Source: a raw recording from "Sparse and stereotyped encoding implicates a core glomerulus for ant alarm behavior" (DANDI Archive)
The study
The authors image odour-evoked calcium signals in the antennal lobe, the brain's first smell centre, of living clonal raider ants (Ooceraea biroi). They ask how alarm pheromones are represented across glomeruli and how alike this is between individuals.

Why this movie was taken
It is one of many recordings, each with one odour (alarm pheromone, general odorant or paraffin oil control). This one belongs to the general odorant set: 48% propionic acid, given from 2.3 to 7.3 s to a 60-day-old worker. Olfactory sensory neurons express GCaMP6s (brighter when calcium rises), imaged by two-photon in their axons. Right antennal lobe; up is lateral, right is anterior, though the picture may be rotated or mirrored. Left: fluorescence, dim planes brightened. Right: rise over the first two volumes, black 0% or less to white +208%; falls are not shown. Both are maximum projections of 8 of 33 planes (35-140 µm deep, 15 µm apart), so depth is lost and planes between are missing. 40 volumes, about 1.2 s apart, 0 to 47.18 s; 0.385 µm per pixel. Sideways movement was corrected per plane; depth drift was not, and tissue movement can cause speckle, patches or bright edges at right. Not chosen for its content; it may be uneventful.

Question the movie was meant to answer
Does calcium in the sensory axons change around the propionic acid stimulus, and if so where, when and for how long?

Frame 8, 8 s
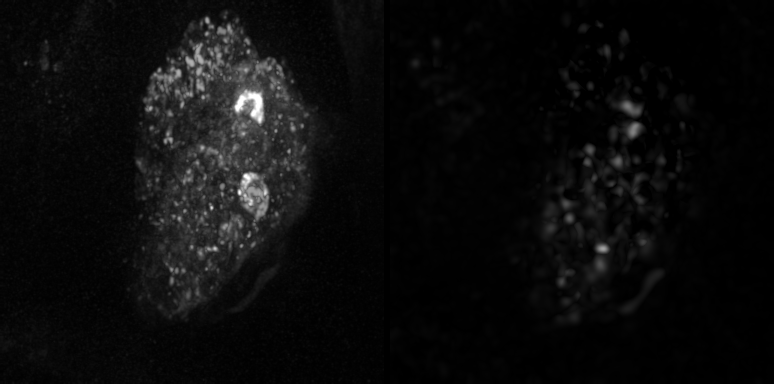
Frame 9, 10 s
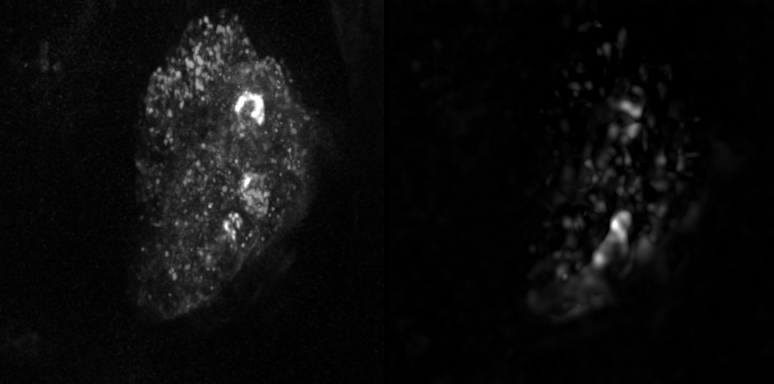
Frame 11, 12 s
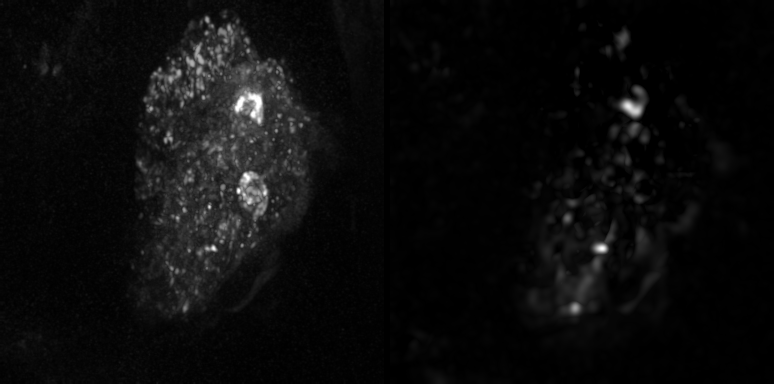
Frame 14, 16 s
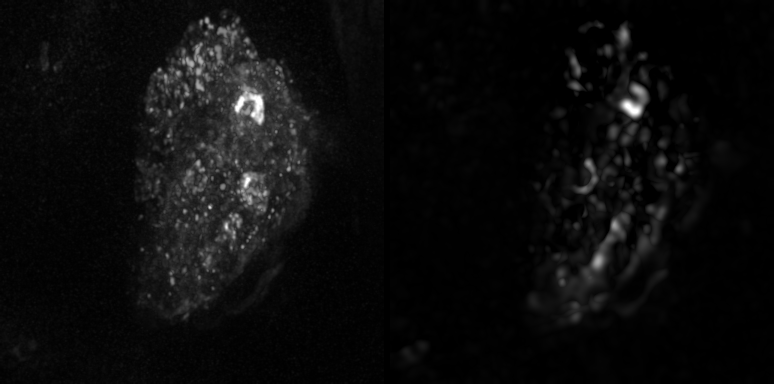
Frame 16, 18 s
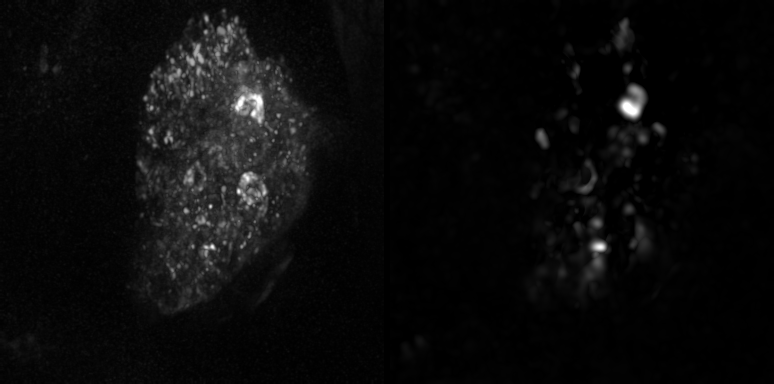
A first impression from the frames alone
A slow, probably odour-driven rise in one glomerulus that far outlasts the 5-s pulse. Seen: a rise appears at 7-8 s, grows smoothly to about 165% at 17-19 s and falls to about 75% by 47 s. It keeps its place and shape while nearby structures jump with each depth shift. Known: GCaMP6s usually decays within seconds, so ten seconds of growth after odour offset is not explained by indicator kinetics alone. Inference: lingering acid, continued receptor firing or slow presynaptic calcium clearance could sustain it. Slow displacement of this glomerulus that later reverses is the main alternative.

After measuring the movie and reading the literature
Slow, lasting smell response to propionic acid
After a five-second puff of propionic acid, one spot in the ant's first smell centre brightened slowly, peaked 8 to 17 seconds after the puff ended and faded over tens of seconds, in 4 of 4 recordings from 3 ants, though lingering acid could be the cause.

Three tests this claim needs could not be run: no paraffin oil movie was offered, single planes were not available for depth registration, and acid at the antenna was not measured.

Within those limits, propionic acid trials are followed by a slow calcium rise in one spot of the raider ant's antennal lobe in 4 of 4 movies from 3 ants. Here the spot starts near 6-8 s, reaches almost 200% at 17-19 s and still stands at 97% at 47 s, although the odour ended at 7.3 s. The plateau is cut by the display ceiling, but pixels that never reach it also peak at 18 s. The first reader's place needs correcting: the bright ring itself fades while the spot at its open side grows, so the responding axons probably lie beside or beneath it.

That fading and a depth jump between frames 5 and 6 leave displacement as a rival in this movie. Against it, the repeat in the same ant lights the same spot within 3 pixels as the lobe stays steadier, and in two other ants the raw fluorescence rises by 169% and 93% while its surround barely changes. Raw fluorescence does not show the rise in either movie of the main ant, where the saturated ring dominates. The maximum projection favours upward noise, yet none of 4380 other lobe positions in the four movies reaches half the spot's rise.

The late peak differs from the two other odours tested: half-maximum at 11-13 s and peak at 16-24 s, against 6-8.5 s and 9.7 s. The long tail does not: at the same position 3-hexanone also stays above half its maximum to the end.

The cause of the slow rise is untested. No fast propionic acid responder appeared in any of the four movies, and 3-hexanone at this position rose quickly. Both lean towards acid that arrives slowly or lingers, but continued firing or slow terminal calcium remain possible. Matching between ants is by position only.

The source paper could not be opened. The nearest paper opened, PMC11265976, reports that propionic acid activates glomerulus G4 and plots such time courses; what is left is the explicit timing. In flies, 5-s odours evoke 40-90 s calcium responses in the same axon terminals, and prolonged responses there have been catalogued. This is a repeatable response of a known kind, of modest interest until the stimulus is measured.

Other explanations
1. Displacement that later reverses, as full cause: about 10%. For: frame 5-6 jump; ring fades as the spot grows; movement components fit the trace with R2 0.90, but the fit is 0.86-0.92 in the five movies printed, so it does not discriminate. Against: 2 other ants brighten in raw fluorescence; repeat rises with a steadier lobe. It can distort amplitude and decay here.
2. Projection artefact: the right panel takes the largest rise over 8 planes, so noise and movement are biased upward, falls are hidden, and 25 of 33 planes are missing. Tested: 0 of 4380 other discs in the propionic acid movies match the spot's amplitude even by half, so this bias alone does not make the spot. It can hide the true plane, mix two structures and leave a falsely long tail. The two-volume baseline and clipping also distort amplitude.
3. Indicator kinetics alone: under 5%; peaks 8-17 s after offset, other odours 9.7 s.
4. Non-odour event (air, pressure): about 5%; no blank movie. The companion paper's methods describe a paraffin check before recording.
5. Slow or lingering acid as cause of the slowness: about 50%, the leading one; not measured.
6. Ring fading as odour inhibition: cannot tell from bleaching, recovery after earlier trials or depth drift. PMC11265976 reports small negative deflections in G2/G3 in young ants.

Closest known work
Nearest: PMC11265976 (opened; passages and methods). Same species, sensor, odour and dose; propionic acid activates G4, time courses plotted. Left as new: only the explicit timing (half rise 11-13 s, peak 16-24 s) and its contrast with two other odours, and even this may be visible in its unseen Figure 4.
PMC3226658 (opened; passages): Drosophila ORN terminals, 5 s odour; delayed second calcium component from internal stores, response durations of about 40-90 s. Differs in species, odours, bioluminescent sensor.
PMC5960692 (opened; passages): Drosophila ORN axons, including propanoic acid; on/off/prolonged classes, most glomeruli falling rapidly after offset and back to baseline within 20 s; near-rectangular odour pulses by PID; acids gave negative responses in some glomeruli. Lower dose (1:200).
PMC6581506 (opened; passages): fly ORN terminal calcium is sustained, unlike firing; but the stimulus itself was long.

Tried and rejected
Movement regression: high fit everywhere, not discriminating. Left-panel brightness at the spot in both movies of the main ant: falls; 17% and 11% of samples saturated by the ring, so it neither supports nor safely refutes. Smoothness ranking: first of 58 in the main movie, but fourth of 47 in the repeat, second of 32 and second of 57 in the other ants. Long tail as an odour-specific feature: rejected, since 3-hexanone at the same position ends at 78% of its maximum and stays above half to 47 s. Search for a fast propionic acid responder to separate delivery from neuron: none found in 4 movies, but only 0-14 smooth discs per movie were available, so weak. Literature searches for acid delivery and acid receptor kinetics gave nothing used.

